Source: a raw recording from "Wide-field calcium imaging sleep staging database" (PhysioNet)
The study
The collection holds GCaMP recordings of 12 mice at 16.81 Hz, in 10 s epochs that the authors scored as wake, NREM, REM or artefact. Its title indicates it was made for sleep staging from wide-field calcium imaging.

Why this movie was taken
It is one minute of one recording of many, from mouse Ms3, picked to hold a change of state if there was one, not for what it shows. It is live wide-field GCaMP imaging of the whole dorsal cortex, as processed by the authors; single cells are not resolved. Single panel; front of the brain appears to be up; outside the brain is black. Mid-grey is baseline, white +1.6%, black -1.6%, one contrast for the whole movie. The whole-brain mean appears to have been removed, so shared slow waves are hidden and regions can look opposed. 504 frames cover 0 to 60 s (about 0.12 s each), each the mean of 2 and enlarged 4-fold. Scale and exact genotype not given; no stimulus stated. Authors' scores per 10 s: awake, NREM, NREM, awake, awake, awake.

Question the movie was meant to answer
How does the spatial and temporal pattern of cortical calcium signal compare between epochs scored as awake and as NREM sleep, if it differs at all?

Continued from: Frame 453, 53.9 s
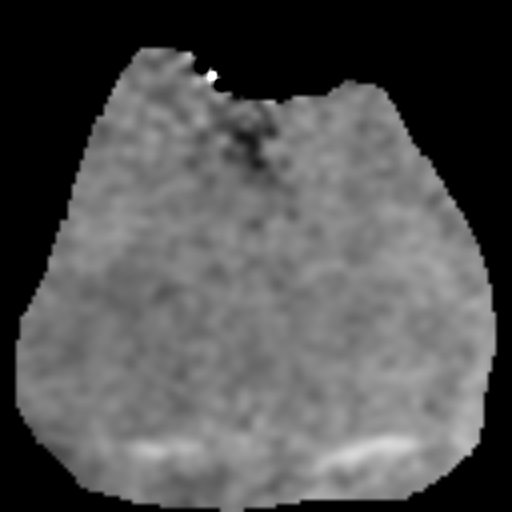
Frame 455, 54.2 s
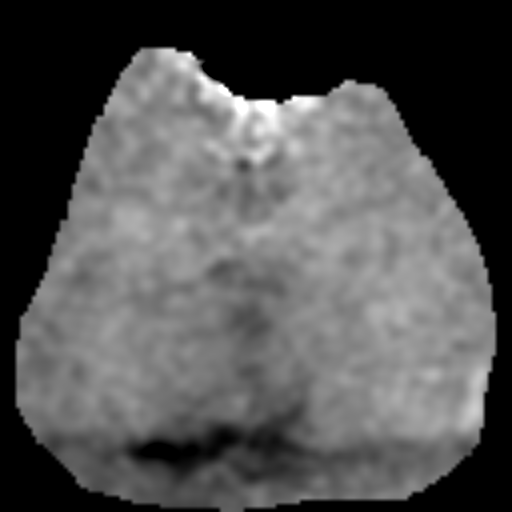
The awake-scored mouse probably makes a quick movement that disturbs the venous sinuses, while most of the cortex shows little change in regional activity. The transverse sinus bands lose their brightness one side at a time: by 54.0 s a mottled low replaces the band in one hemisphere, with bright rims along the nearby edge, and by 54.2 s that low has softened while a deeper one runs along the other band and across the midline. The frontal edge goes from mostly dark to saturated over the same quarter second.

GCaMP decay and ordinary blood-volume responses are probably too slow for these reversals. In other mice even twitches and posture changes can raise intracranial pressure sharply, and that pressure alters venous outflow (PMC8802326). A venous surge or a slight tilt of the brain is more likely here than a sideways shift of the whole brain, which would leave bright and dark pairs along vessels everywhere; none are seen. Body movement itself is not shown.

A fainter low along the posterior midline joins the band at 54.2 s, as the sagittal sinus meets the transverse sinuses. This supports the venous reading, although reduced retrosplenial activity could add to the midline low.

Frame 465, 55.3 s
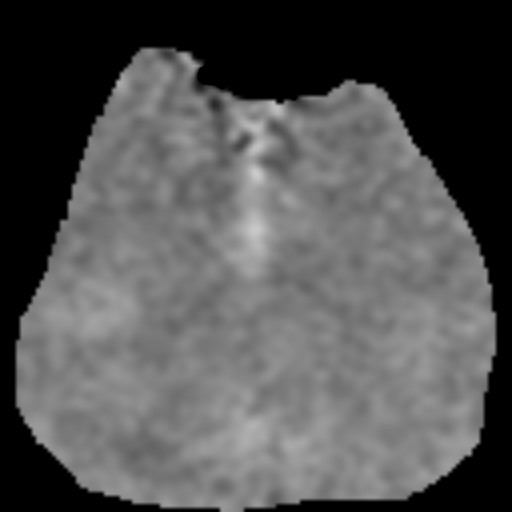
The venous sinuses and brain edges probably settle after the quick movement, and the awake-scored cortex returns to weak regional contrast. The deep low along the transverse sinuses and the fainter midline low are almost gone by 54.4 s. GCaMP decay or a neuronal recovery would not normally clear so sharp a band that fast, so this reversal supports a mechanical or venous cause and makes reduced retrosplenial activity less likely as a cause of the midline low. A small bright area near the sinus confluence replaces it and then weakens, while a residual low in one posterior hemisphere fades over about a second, perhaps as venous blood volume recovers.

Lateral somatosensory cortex of one hemisphere is faintly raised, about 0.2% at 54.6–55.1 s, and is falling back by 55.3 s, with little change opposite. Whisker or limb feedback after a movement could drive it, but the change is barely above noise.

The sagittal sinus streak brightens by 54.3 s, dims around 55.1 s and strengthens again without a matching cortical change, as a vascular or motion signal would.

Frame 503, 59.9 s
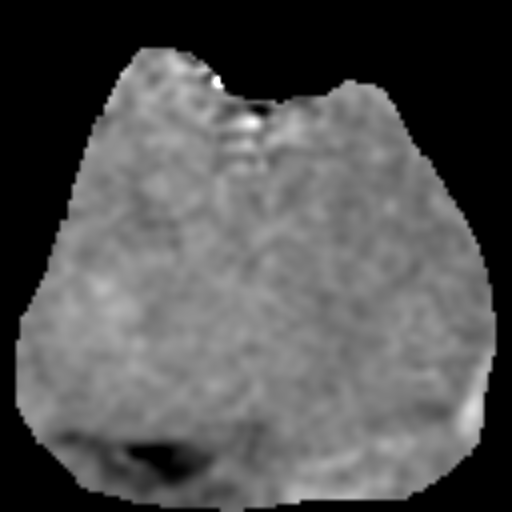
The awake-scored mouse probably moves repeatedly, while its cortex shows only brief, modest regional swings. Somatosensory and parietal cortex falls to about -0.3 to -0.4% on both sides at 55.8–56.4 s and recovers by 56.8 s, as one lateral margin and the posterior edge flash. Medial motor cortex and the adjoining midline, raised by about 0.3–0.4% since the previous movement, drop back by 57.0 s. A second bilateral parietal low comes at 58.0–58.9 s, nearly equal on the two sides, and recovers by 59.2 s. Motor drive with reduced sensory-area firing is possible, but motion or blood absorption may contribute to both swings.

The transverse sinus band is bright at 56.9 s, darkens for about a tenth of a second at 58.8 s, then passes the dark limit from 59.4 s to the end, while the opposite posterior and lateral margins brighten by 59.9 s. This repeats the 7.4 and 29.0 s patterns, supporting a movement late in the NREM epoch too.

Overall, the second NREM epoch held longer and stronger parietal and posterior activations than any other, and both NREM epochs held posterior pulses that the last 30 s lacked. The early awake bouts overlap with them, and mean removal hides shared slow waves, so this minute shows no unique sleep signature.

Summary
The mouse's cortex works as linked areas driven by thalamic, callosal and arousal inputs; GCaMP reports their summed calcium, here as differences from the brain-wide mean. In the first awake epoch, posterior parietal or visual cortex pulsed at 5.3 and 6.1 s and led into bilateral medial parietal and posterior sensorimotor activation at 6.4 s, then a more anterior bout at 9.2 s. In the first NREM-scored epoch, posterior pulses of about a quarter second came at 11.4, 13.1, 13.9, 19.0 and 19.7 s, the later ones in pairs about 0.7 s apart and stronger in one hemisphere, with a weaker medial rise at 14.6 s. In the second, somatosensory cortex stayed raised from about 20.2 to 24.9 s. The strongest activation, 26.4–28.4 s, recruited parietal and visual areas in a staggered order while motor cortex fell below the mean, probably partly as a relative and a blood-volume effect. Posterior cortex fell below the mean at 31.0 s. Later awake epochs held no such pulse, only modest bilateral swings (36.8, 43.8, 45.5, 52.5, 56.2, 58.4 s). Abrupt sinus and edge signals, probably movement, were frequent when awake (such as 7.4, 41.6, 47.5, 54.2, 59.4 s) and absent from about 16 to 27.8 s, though no behaviour is shown.

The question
The movie answers it partly. Posterior pulses numbered two in the first awake epoch, about seven in the NREM epochs and none in the last 30 s. Medial parietal cortex of one hemisphere exceeded 0.4% for about 2 s in the first awake epoch, 1 s in the first NREM epoch, 7 s in the second and never afterwards. The long, strong activation therefore belongs to the second NREM epoch, not to NREM as such. The difference is not exclusive: the map of the awake bout at 6.4–7.2 s nearly matches those at 20.8 and 27.3 s (correlations about 0.9), and another recording of this mouse shows similar pulses in awake-scored epochs. The pattern did not switch abruptly at 10 or 30 s. Removing the mean hides shared slow waves, the 10 s scores could conceal brief arousals, blood volume probably contaminates the largest maps, and one minute holds only two NREM epochs.

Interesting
1. Medial parietal and posterior sensorimotor cortex was recruited in both states (6.4, 14.6, 20.8, 27.2 s). It could be a connected hub reached by sleep bursts and waking movement alike. Recurrence is certain, its cause is not: the same vessel-shaped detail returned each time, and the sagittal sinus brightened about 1.0–1.2 s later in each long bout, so blood volume contributes. Test: compare event maps across mice, with EEG, EMG, reflectance and the mean restored, then silence callosal or thalamic input.

2. The 26.4–28.4 s activation just before the awake score could be a micro-arousal that begins waking, or an extended up state. An edge flash at 27.9 s suggests movement, but more than a second after the rise began. Short micro-arousals lower motor cortex firing in other mice (PMC13183868), as the motor low here might reflect. Confidence is low to moderate. Test: align many NREM-to-wake transitions to EMG, pupil and noradrenaline sensor signals, with reflectance imaging to measure blood and motion.

3. Posterior pulses in NREM mostly favoured the same hemisphere, about two to one (13.1, 13.9, 19.0, 19.7 s), whereas the awake pair and the 25.9 s pulse were nearly symmetric. A fixed optical or expression bias alone would not vary so, which leaves room for partly independent local dynamics, although another recording of this mouse shows the bias in wake too. Test: bilateral electrode recordings, before and after callosal silencing.

